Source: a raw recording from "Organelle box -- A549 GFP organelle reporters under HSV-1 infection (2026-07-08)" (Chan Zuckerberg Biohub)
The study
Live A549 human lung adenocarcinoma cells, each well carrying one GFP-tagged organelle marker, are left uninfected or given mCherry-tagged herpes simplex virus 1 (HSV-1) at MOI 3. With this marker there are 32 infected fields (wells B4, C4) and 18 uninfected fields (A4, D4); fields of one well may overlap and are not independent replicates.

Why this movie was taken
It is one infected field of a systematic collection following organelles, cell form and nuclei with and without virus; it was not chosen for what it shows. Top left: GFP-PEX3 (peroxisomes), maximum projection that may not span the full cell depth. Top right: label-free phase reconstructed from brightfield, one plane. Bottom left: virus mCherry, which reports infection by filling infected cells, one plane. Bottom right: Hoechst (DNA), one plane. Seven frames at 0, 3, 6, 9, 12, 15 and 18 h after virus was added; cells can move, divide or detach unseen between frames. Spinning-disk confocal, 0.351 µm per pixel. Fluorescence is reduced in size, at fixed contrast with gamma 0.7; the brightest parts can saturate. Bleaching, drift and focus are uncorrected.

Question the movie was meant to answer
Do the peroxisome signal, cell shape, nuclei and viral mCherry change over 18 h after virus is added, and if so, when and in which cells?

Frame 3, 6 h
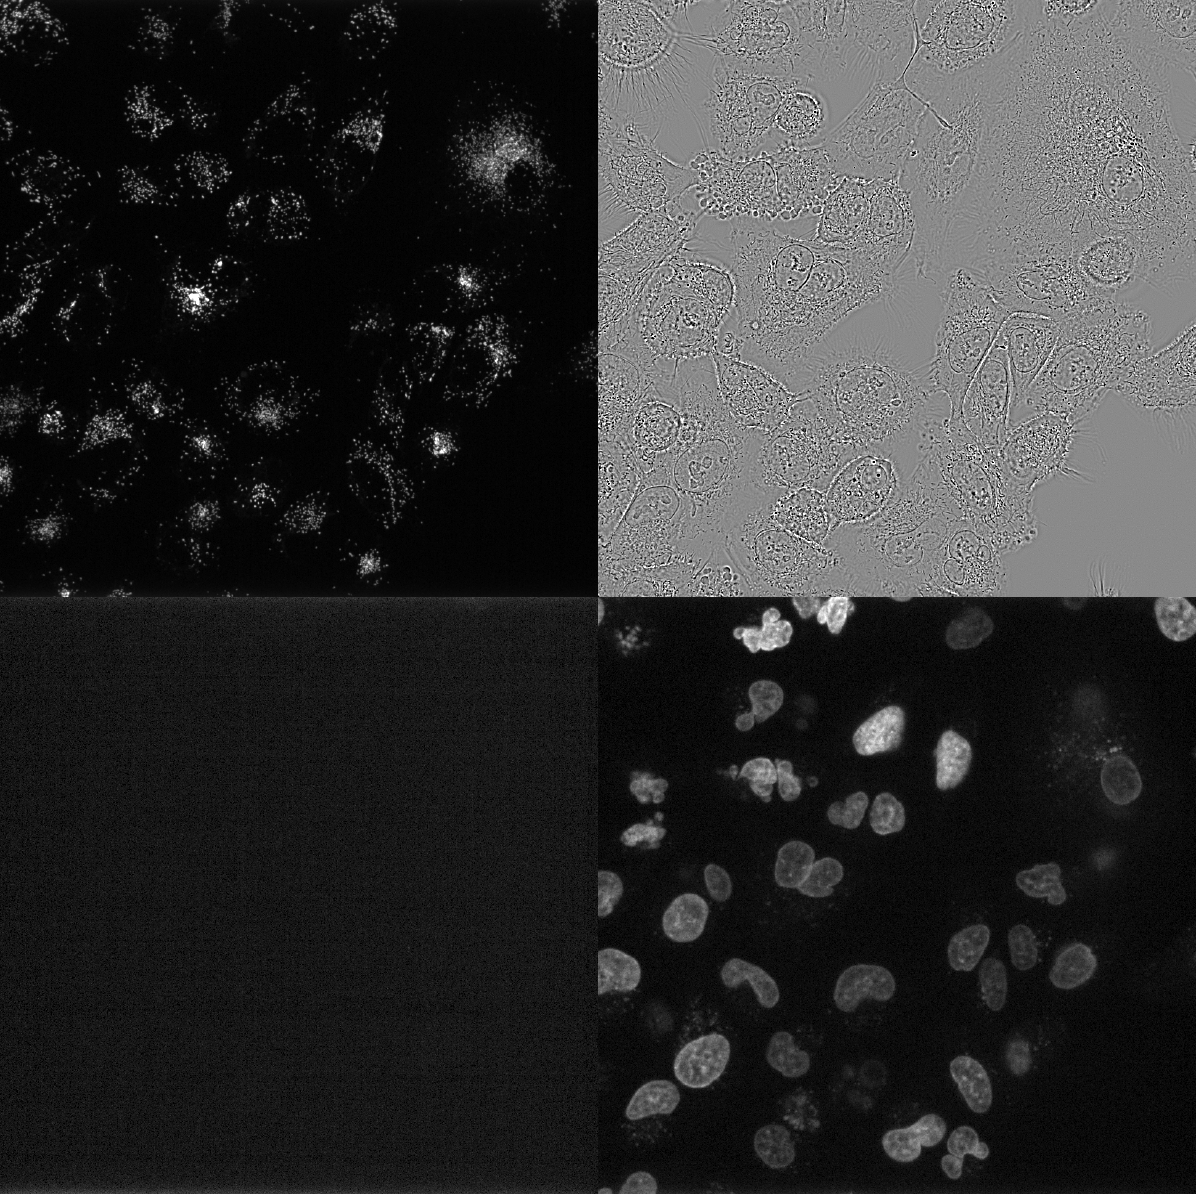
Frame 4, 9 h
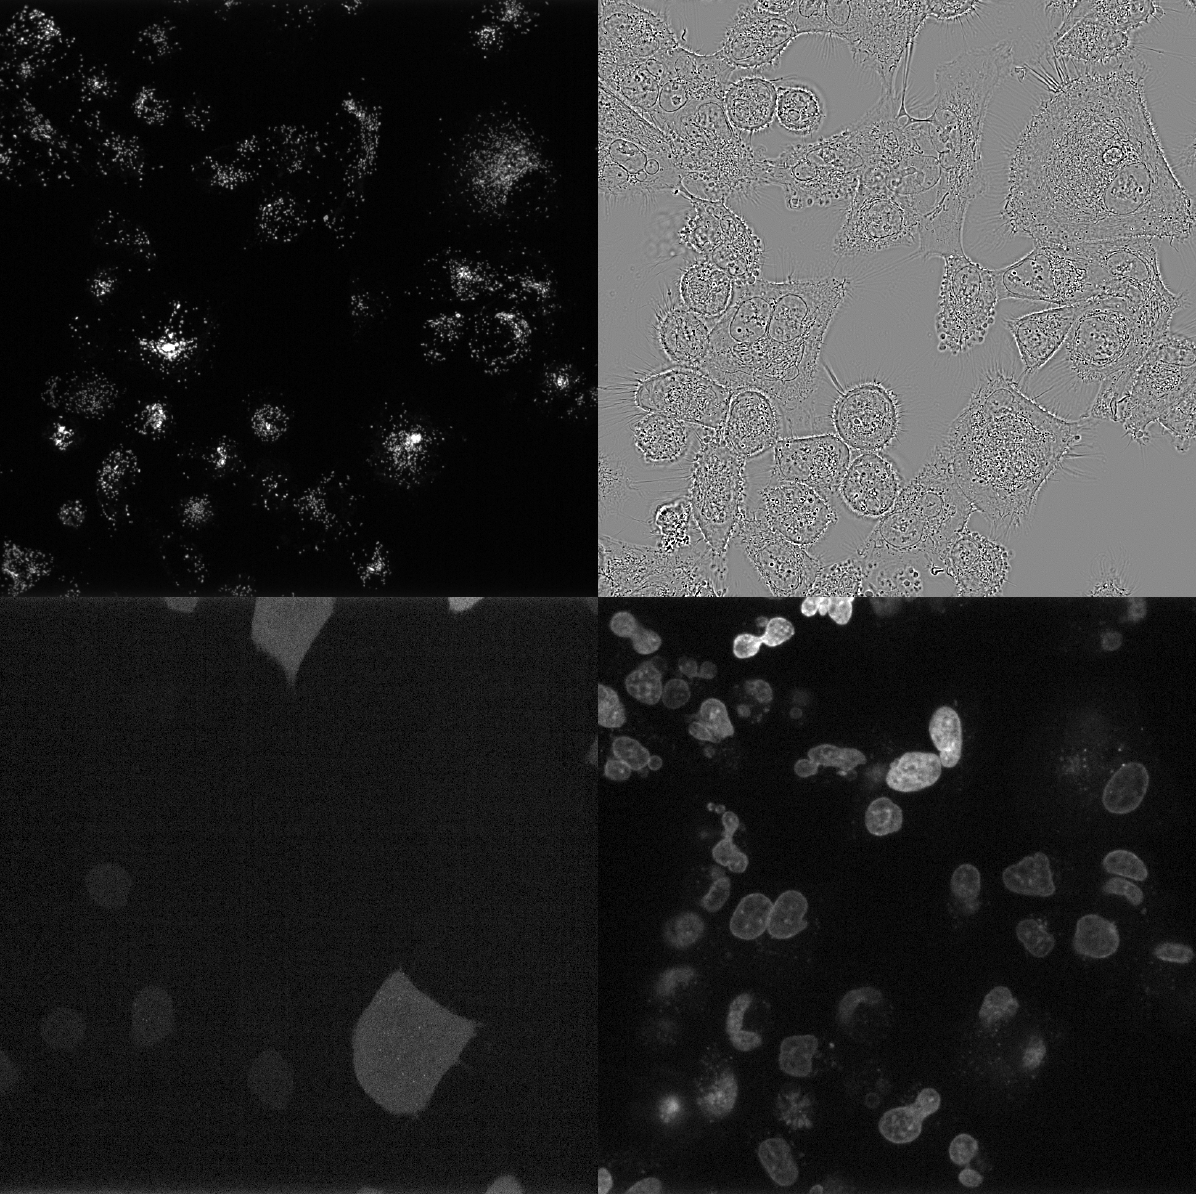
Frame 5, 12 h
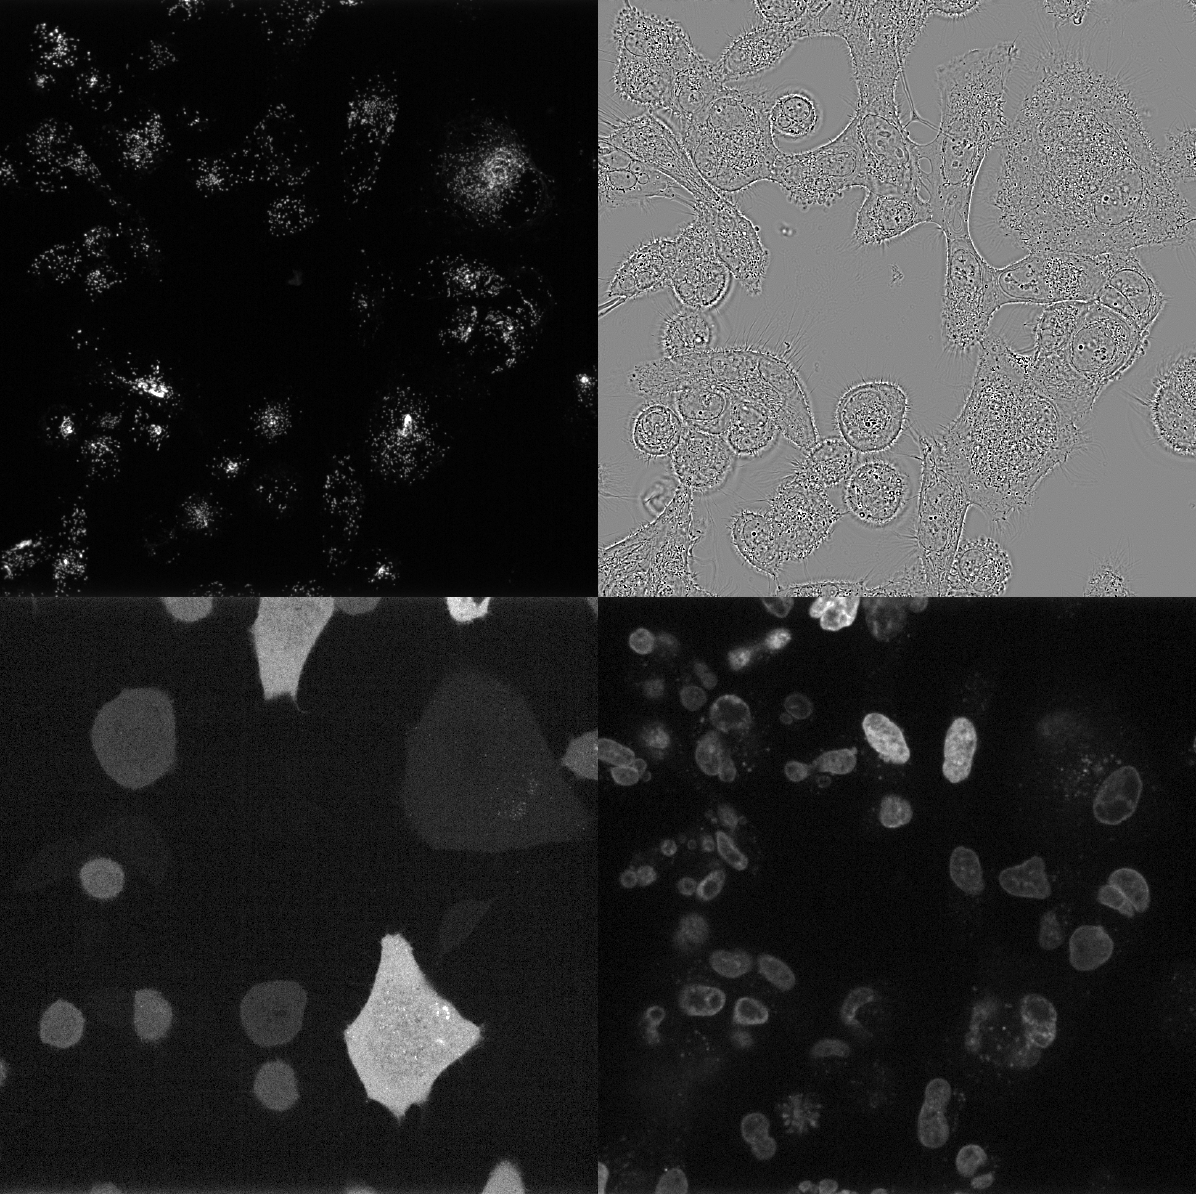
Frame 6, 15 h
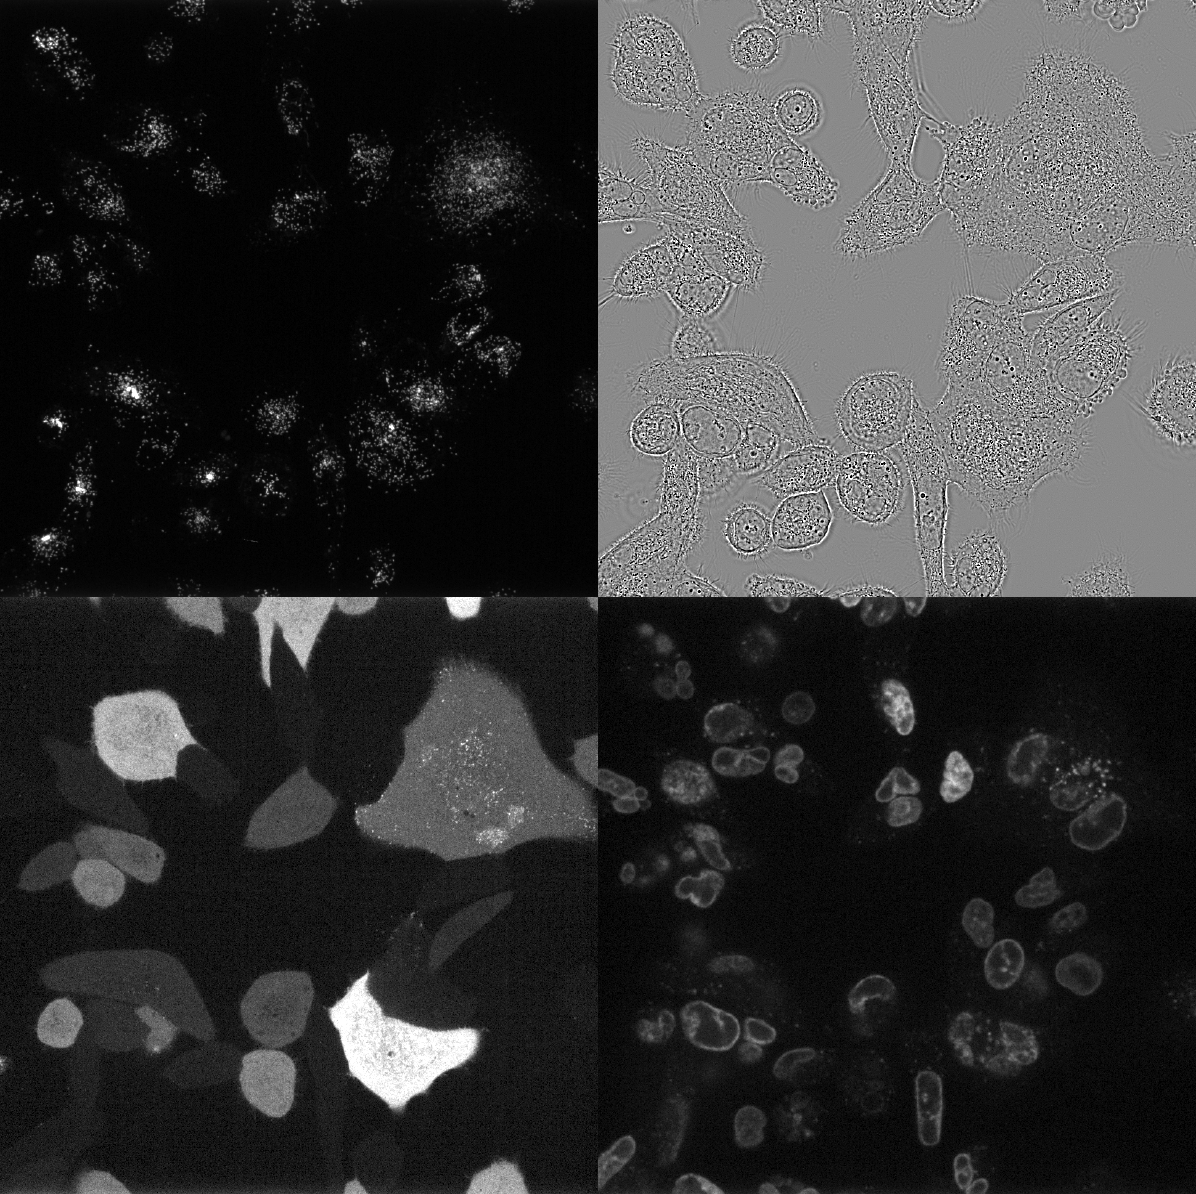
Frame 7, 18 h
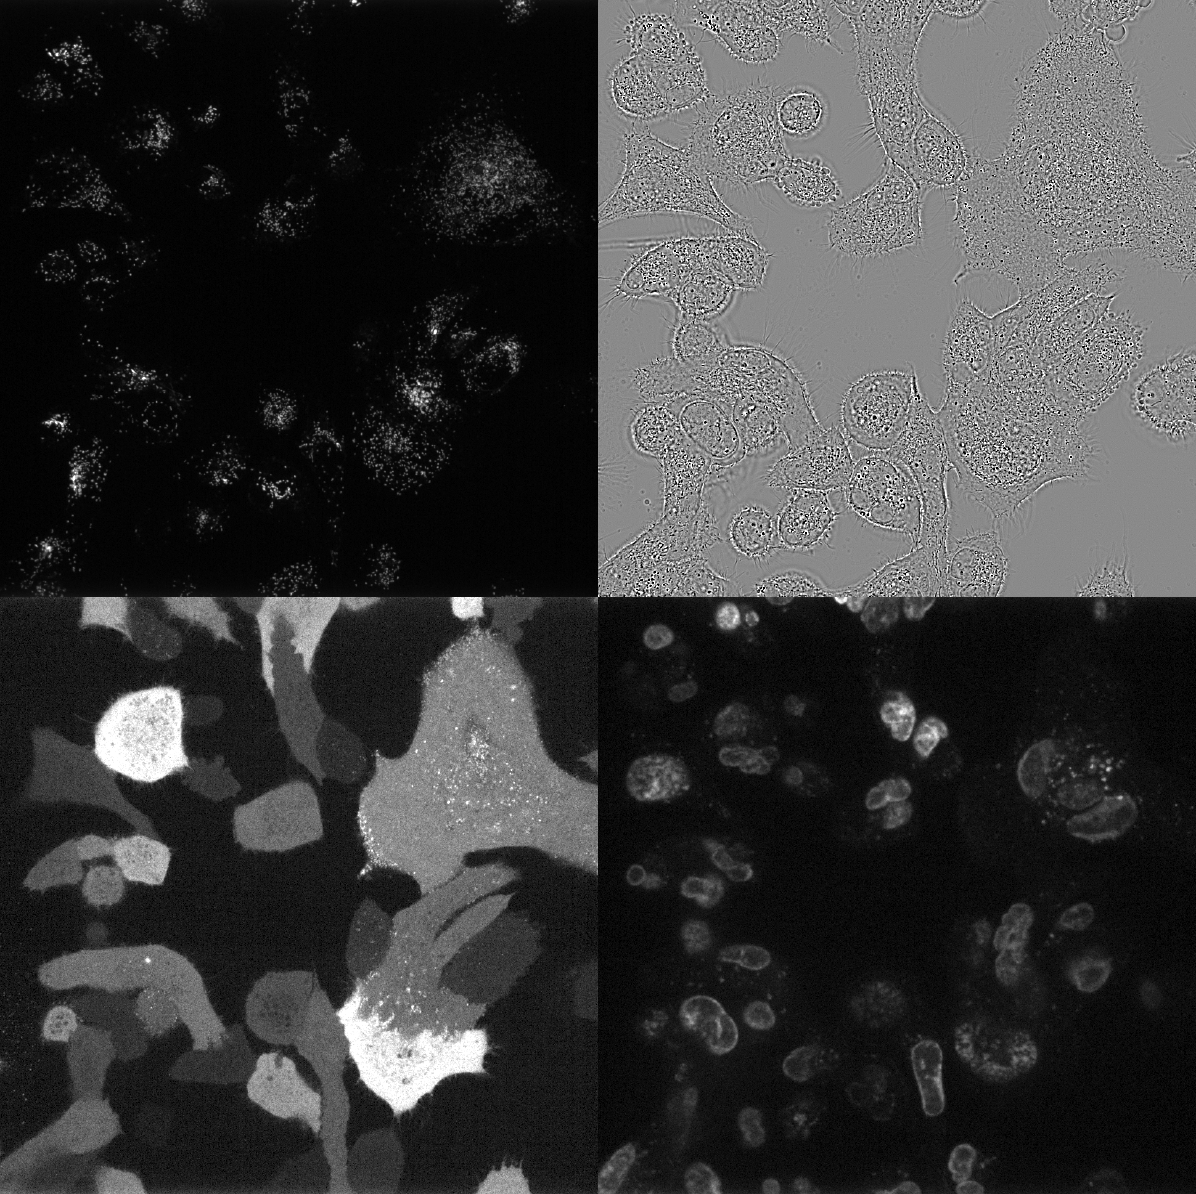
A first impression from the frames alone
PEX3 signal starts falling before most cells express the viral reporter, and keeps falling while peroxisomes stay discrete. GFP-PEX3 is about a fifth below its start at 6 h, when only two or three cells carry trace mCherry, and is about half by 18 h. The giant cell had lost more than half of its own signal by 9 h, before visible mCherry and while still broadly spread. Uninfected fields hold their signal, so general bleaching does not explain it. Other work reports more peroxisome biogenesis during HSV-1 infection, so dimming is unexpected. Loss of tagged PEX3 by host shutoff or turnover, real loss of peroxisomes, or a soluble response reaching cells that do not yet express the virus are all guesses.

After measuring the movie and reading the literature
Peroxisome-marker signal falls before viral reporter shows
In 3 of 3 virus-treated fields, and 0 of 3 untreated ones, the total glow of a peroxisome marker had fallen by about a fifth at 6 hours, when almost no cell showed the virus's red reporter, and by half or more at 18 hours; the cause is untested.

The tests that would decide the cause (full-depth stacks, a second peroxisome marker, inactivated or shutoff-deficient virus) cannot be run on these movies. What can be seen is this. GFP-PEX3 is 0.81 of its start at 6 h and 0.50 at 18 h here. At 6 h 0 of 42 nuclei pass an mCherry threshold; at 9 h 7 of 47 do. The drop occurs in 3 of 3 infected fields (0.78-0.81 at 6 h, 0.35-0.50 at 18 h) and 0 of 3 uninfected fields (1.00-1.18, 1.04-1.35), from two wells per condition.

The bleaching argument needs correcting. Isolated peroxisomes lose 22-32% of their light without virus by 18 h. Controls hold their total because spots multiply 1.36 to 1.87-fold, while infected fields end at 0.59-0.83. At 6 h spot counts overlap by one field per group, and light per spot is below all controls in two of three infected fields, so the early drop is partly missing spots and partly extra dimming.

Could the projection produce it? Dimming to 0.7 hides only 6% of spots. Lateral crowding does not explain the 6 h loss, because the light covers as much area as before or more (1.05-1.19). Limited depth remains open. Single-plane Hoechst also falls early in infected fields only (0.51-0.64 against 0.92-1.04 at 6 h), which means the change is not specific to PEX3 and may include focus or lifting.

The giant cell, one example, is weak evidence. It loses 54% by 9 h, before mCherry at 12 h, but its peroxisome cloud shrinks to about half its radius, then spreads again with more detected spots and an almost flat total. Simulated contraction alone costs 24-44% of the light, which covers much of that loss; its low total at 18 h, after spreading, is not covered.

My best explanation, inferred at about 55%, is that infected cells stop making host protein and dividing before the reporter is visible. HSV-1 removes roughly 30% of host mRNA per hour in fibroblasts. Against it, spots fall below their start, and PEX3 does not consistently follow mCherry within fields. A medium effect is not excluded.

No paper accompanies the record. The nearest published statement on peroxisomes is the reverse, a rise in number with HSV-1. I searched without finding a PEX3 decline, but did not read the proteomic tables. As a likely sign of host shutoff it is a new case of a known kind.

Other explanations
1. Limited depth or focus as cells round or lift: about 20% as the main cause. For: retraction, early infected-only Hoechst loss in one plane, nuclei blurring in the giant cell. Against: lateral extent is unchanged or larger at 6 h. Depth itself cannot be tested from a projection.

2. Lateral crowding in the maximum projection: about 5% field-wide. Tested and insufficient; a real contributor in the giant cell at 9 h.

3. Peroxisome loss or active PEX3 degradation: about 15%. For: spot number 0.59-0.83 at 18 h; a 30% dimming hides only 6% of spots. Against: marker loss and organelle loss cannot be separated.

4. Bleaching alone: does not fit, since controls keep their totals, assuming equal exposure (not recorded). Dimming in controls may be bleaching, dilution or smaller spots.

5. Medium, virus-stock or well effect: about 5%. No mock-inoculum or inactivated-virus well is described, and each condition has only two wells.

6. Soluble response in uninfected neighbours: cannot be tested; mCherry-negative cells cannot be called uninfected.

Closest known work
Nearest opened: PMC7925104 (passages). HSV-1 host shutoff from 2 h, modelled loss of about 30% of host mRNA per hour, host transcription at 10-20% by 8 h. Same: an early, general fall in host expression. Differs: RNA, fibroblasts, no peroxisome imaging in the passages read. Left as new: a time course of a tagged peroxisome protein in live A549 cells.

PMC7539533 (opened, passages): HSV-1 proteomics over 2-18 h; 496 host proteins fall more than 2-fold, with most change late. The passages do not name PEX3; its tables were not read, so a published PEX3 value may exist.

PMC9366835 (opened, passages): states that peroxisome numbers increase in HSV-1, citing the group's earlier paper. Opposite direction for number. The cited paper was not found by search and not opened.

PMC5320731 (opened, passages): HSV-1 VP16 dampens peroxisomal MAVS signalling; no PEX3 loss in the passages.

PMC7064786 (abstract in a check, not opened): HIV-1 Vpu depletes peroxisomes through microRNAs; another virus and mechanism.

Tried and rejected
- mCherry-positive against -negative nuclear territories: sign inconsistent across 3 fields and 12 comparisons; territories miss distant peroxisomes.
- Total per nucleus: same direction, but infected nuclei fragment and blurred patches are segmented.
- Detection-threshold artefact: tested, small. Field-wide crowding: tested, small at 6 h. Nearest-neighbour distance was uninformative: it stays at about 5.4 px, near the detector's own spacing limits, in all six fields.
- Saturation and background: negligible.
- My earlier wording that per-spot dimming to 6 h is the same in both conditions: narrowed, since light per spot is lower in 2 of 3 infected fields.
- Giant cell as best example: rejected.
- Not done: tracking single cells to mCherry onset (3 h gaps).

